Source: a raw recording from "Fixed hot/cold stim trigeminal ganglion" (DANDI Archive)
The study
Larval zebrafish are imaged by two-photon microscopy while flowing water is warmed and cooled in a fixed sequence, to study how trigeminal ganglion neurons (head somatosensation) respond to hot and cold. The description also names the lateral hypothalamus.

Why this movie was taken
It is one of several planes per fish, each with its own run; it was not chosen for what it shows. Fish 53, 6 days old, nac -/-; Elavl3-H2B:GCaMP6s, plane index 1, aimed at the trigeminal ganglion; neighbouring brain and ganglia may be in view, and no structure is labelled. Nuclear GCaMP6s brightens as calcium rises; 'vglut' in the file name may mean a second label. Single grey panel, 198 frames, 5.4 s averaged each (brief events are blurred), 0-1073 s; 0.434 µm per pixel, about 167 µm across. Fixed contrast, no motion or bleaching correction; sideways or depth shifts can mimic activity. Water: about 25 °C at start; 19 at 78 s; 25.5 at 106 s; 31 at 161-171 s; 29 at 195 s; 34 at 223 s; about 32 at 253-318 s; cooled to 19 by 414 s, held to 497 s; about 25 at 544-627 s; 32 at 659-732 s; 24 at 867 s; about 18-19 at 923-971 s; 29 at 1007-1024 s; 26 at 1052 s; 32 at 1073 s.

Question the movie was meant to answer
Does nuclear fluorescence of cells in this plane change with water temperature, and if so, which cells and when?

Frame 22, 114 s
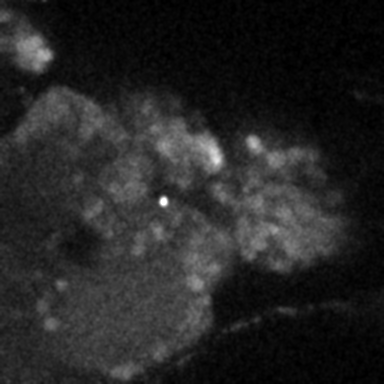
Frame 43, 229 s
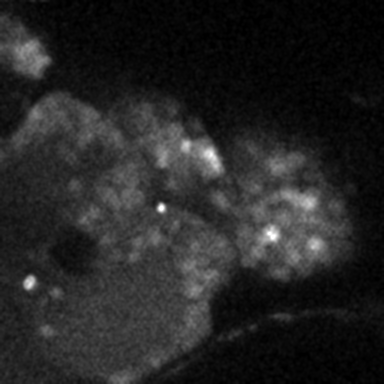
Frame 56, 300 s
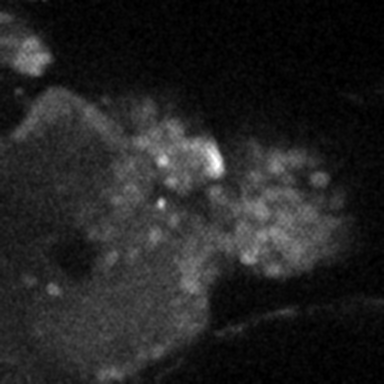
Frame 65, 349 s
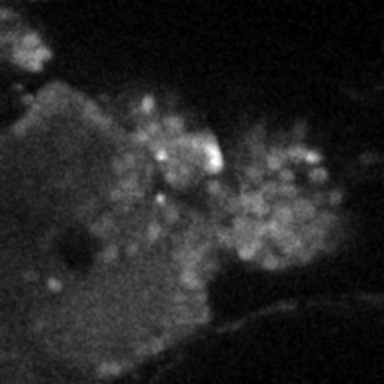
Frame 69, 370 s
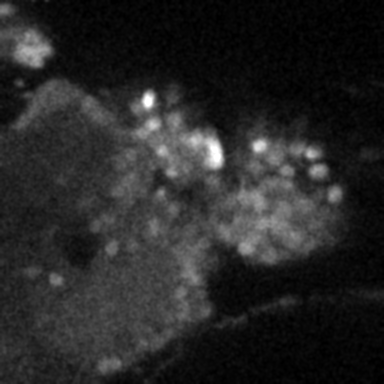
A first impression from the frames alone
A deep brain cell taken as heat-linked also lights just after the first cold minimum, so it may track warming or arousal. The notes link this site to warm spells. It is bright at 229-245, 664-703, 1040 and 1073 s, in water of roughly 26-34 °C. The contact sheet also shows a strongly bright nucleus at 87 s, about 9 s after the 19 °C minimum, when the water is still cool but rewarming. Its offset from the dim companion is nearly the same at 87, 229, 664 and 1073 s, so this is probably one cell or a touching pair. Warming direction covers 87, 664 and 1073 s, but 1040 s falls while the water cools from 29 to 26 °C. A central neuron that integrates change, rebounds after cold or follows arousal or struggling would fit better than a heat relay (inference). Depth could contribute at 87 s, but the companion stays at similar brightness.

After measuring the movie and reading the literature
One 'heat cell' is probably two neighbouring nuclei
A deep brain spot thought to be one cell lighting both in warm water and just after cold is probably two overlapping nuclei that come into focus at different depths as the tissue moves with water temperature, and the flash after cold did not recur in the two later rewarmings, so it is not good evidence for a warming or arousal neuron.

No z-stack, second simultaneous plane or tail record exists, so cell identity and arousal cannot be settled.

The first reader took a deep brain site as one heat-linked cell that also lit just after the first cold minimum, and proposed warming, rebound or arousal. The flash at 87 s is there: the site is 2-4 times brighter than in early frames with the most similar focus.

It is probably not the same nucleus as the one lit in the main warm bouts. Of 55 bright frames, 27 show a horizontal shape (A, including 87 and 1073 s) and 28 an oblique or rounder one (B, including 229, 664 and 1040 s). Their distances from the companion differ, 11.05 against 12.08 um in 13 frames each, and the companion fades in the deepest B frames. The main count against me is that shape follows depth: r -0.90, and 53 of 55 frames share shape with their nearest-depth match. One irregular nucleus cut at changing levels could do this. One frame speaks clearly against it: at 648 s the site is horizontal, while its best depth matches are oblique or rounder (r 0.90-0.91). That match is imperfect. Absence of B from plane 2 fits both readings. I put two nuclei at 75% and one at 20%.

The rewarming idea is weak in either case. A was already rising at 65 s, while water cooled through 20 C. It flashed in 1 of 3 rewarmings from cold: 0.62 in the first, then 0.18 and 0.22 with companion still visible. Focus in those later frames was not identical (r 0.66-0.83 with frame 17), so part of the failure could be depth. In favour of warming, A correlates modestly with temperature change (rho 0.44) and brightens at 648 and 1073 s during warming; plane 2 gives no clear relation to temperature. At 87 s image shift and sharpness are ordinary, but a brief struggle could hide in a 5.4 s average.

B is truly active. It stayed dark for about 20 s in 29 C water and then appeared at 1029 s between two frames of similar focus; it was also dark at 29-31 C at 163-202 s. With 3 bouts, it is usually warm-linked and not a simple thermometer.

Could processing have made this? Uncorrected drift in depth is what lets two sources, or two sections of one nucleus, look like one trace; contact-sheet sampling hid the changing shape. The smoothing and 5.4 s averaging can blur neighbours together and hide brief movement. They would not by themselves create a bright spot.

Neither record nor searches report this site. Nearest is PMC10310322, which already describes rate-of-heating, cold-excited and mixed neurons in this animal. Nothing new is established here beyond a warning about focus drift locked to temperature.

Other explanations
1) One irregular nucleus cut at changing depth: about 20%. For: shape-depth r -0.90, 53 of 55 nearest-depth frames agree, intermediates at 261, 714-719 and 1057 s, and absence of B from plane 2 fits too. Against: frame 120, two groups rather than a smooth range. Even then, the post-cold event failed in 2 of 3 rewarmings.
2) Constantly bright cell brought in by depth at 87 s: under 5%. Against: frames 2-4 dim. Depth may still add to the size of the rise.
3) Warming-direction or post-cold rebound neuron: about 7%. For: plane 1 A vs dT/dt rho 0.44 (n = 109 autocorrelated frames), transients at 153, 207, 648, 1062-1073 s during warming. Against: onset while cooling; maxima 0.18 (498-530 s) and 0.22 (972-1000 s) against 0.62, with companion 0.26 and 0.29; no clear temperature relation in plane 2 (rho 0.17, p 0.22, n = 52). Caveat: with the corner excluded those frames match frame 17 at only 0.66-0.83, so part of the failure could be depth.
4) Arousal or struggle (a cause, compatible with one or two cells): cannot tell. Shift at 87 s 0.54 px (median 0.45, 95th percentile 1.3), ordinary sharpness, but 5.4 s averaging would hide a brief struggle. Other spots also rise at 87 s relative to matched frames, which could be shared state, cold cells or depth.

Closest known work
PMC10310322 (opened, passages) is nearest: larval zebrafish, H2B:GCaMP6s with vglut2a-mCherry, two-photon planes, random laser heat with tail recording. It reports heat-driven, behaviour-driven and mixed neurons, including rate-of-heating and cold-excited hindbrain classes. Same: central neurons that follow temperature change or behaviour are a known kind. Differs: laser heat rather than flowing hot and cold water, and classified populations rather than one site. PMC12151342 (opened, passages): swim starts depend on the temperature derivative, and models of the same mixed neurons. PMC10624821 (not opened, search abstract only): Drosophila ON responses independent of direction of change. Left as new here: nothing established; only a caution that drift merged two apparent sources at one site.

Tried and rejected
First registration failed on a library option, redone. First clustering was contaminated: the peak finder had captured the companion or a neighbour in many frames and gave no clean two-group result (silhouette 0.38 for two, 0.47 and 0.48 for three and four); repeated with a restricted window. Plane 2 as proof of two nuclei: withdrawn, since one nucleus predicts it too. Two-template mixture: frame 17 gets A 0.50 and B 0.17, 1073 s gets A 0.50 and B 0.29, so mixing cannot be read reliably. Struggle at 87 s: no sign, not decisive. Temperature correlations are descriptive only.

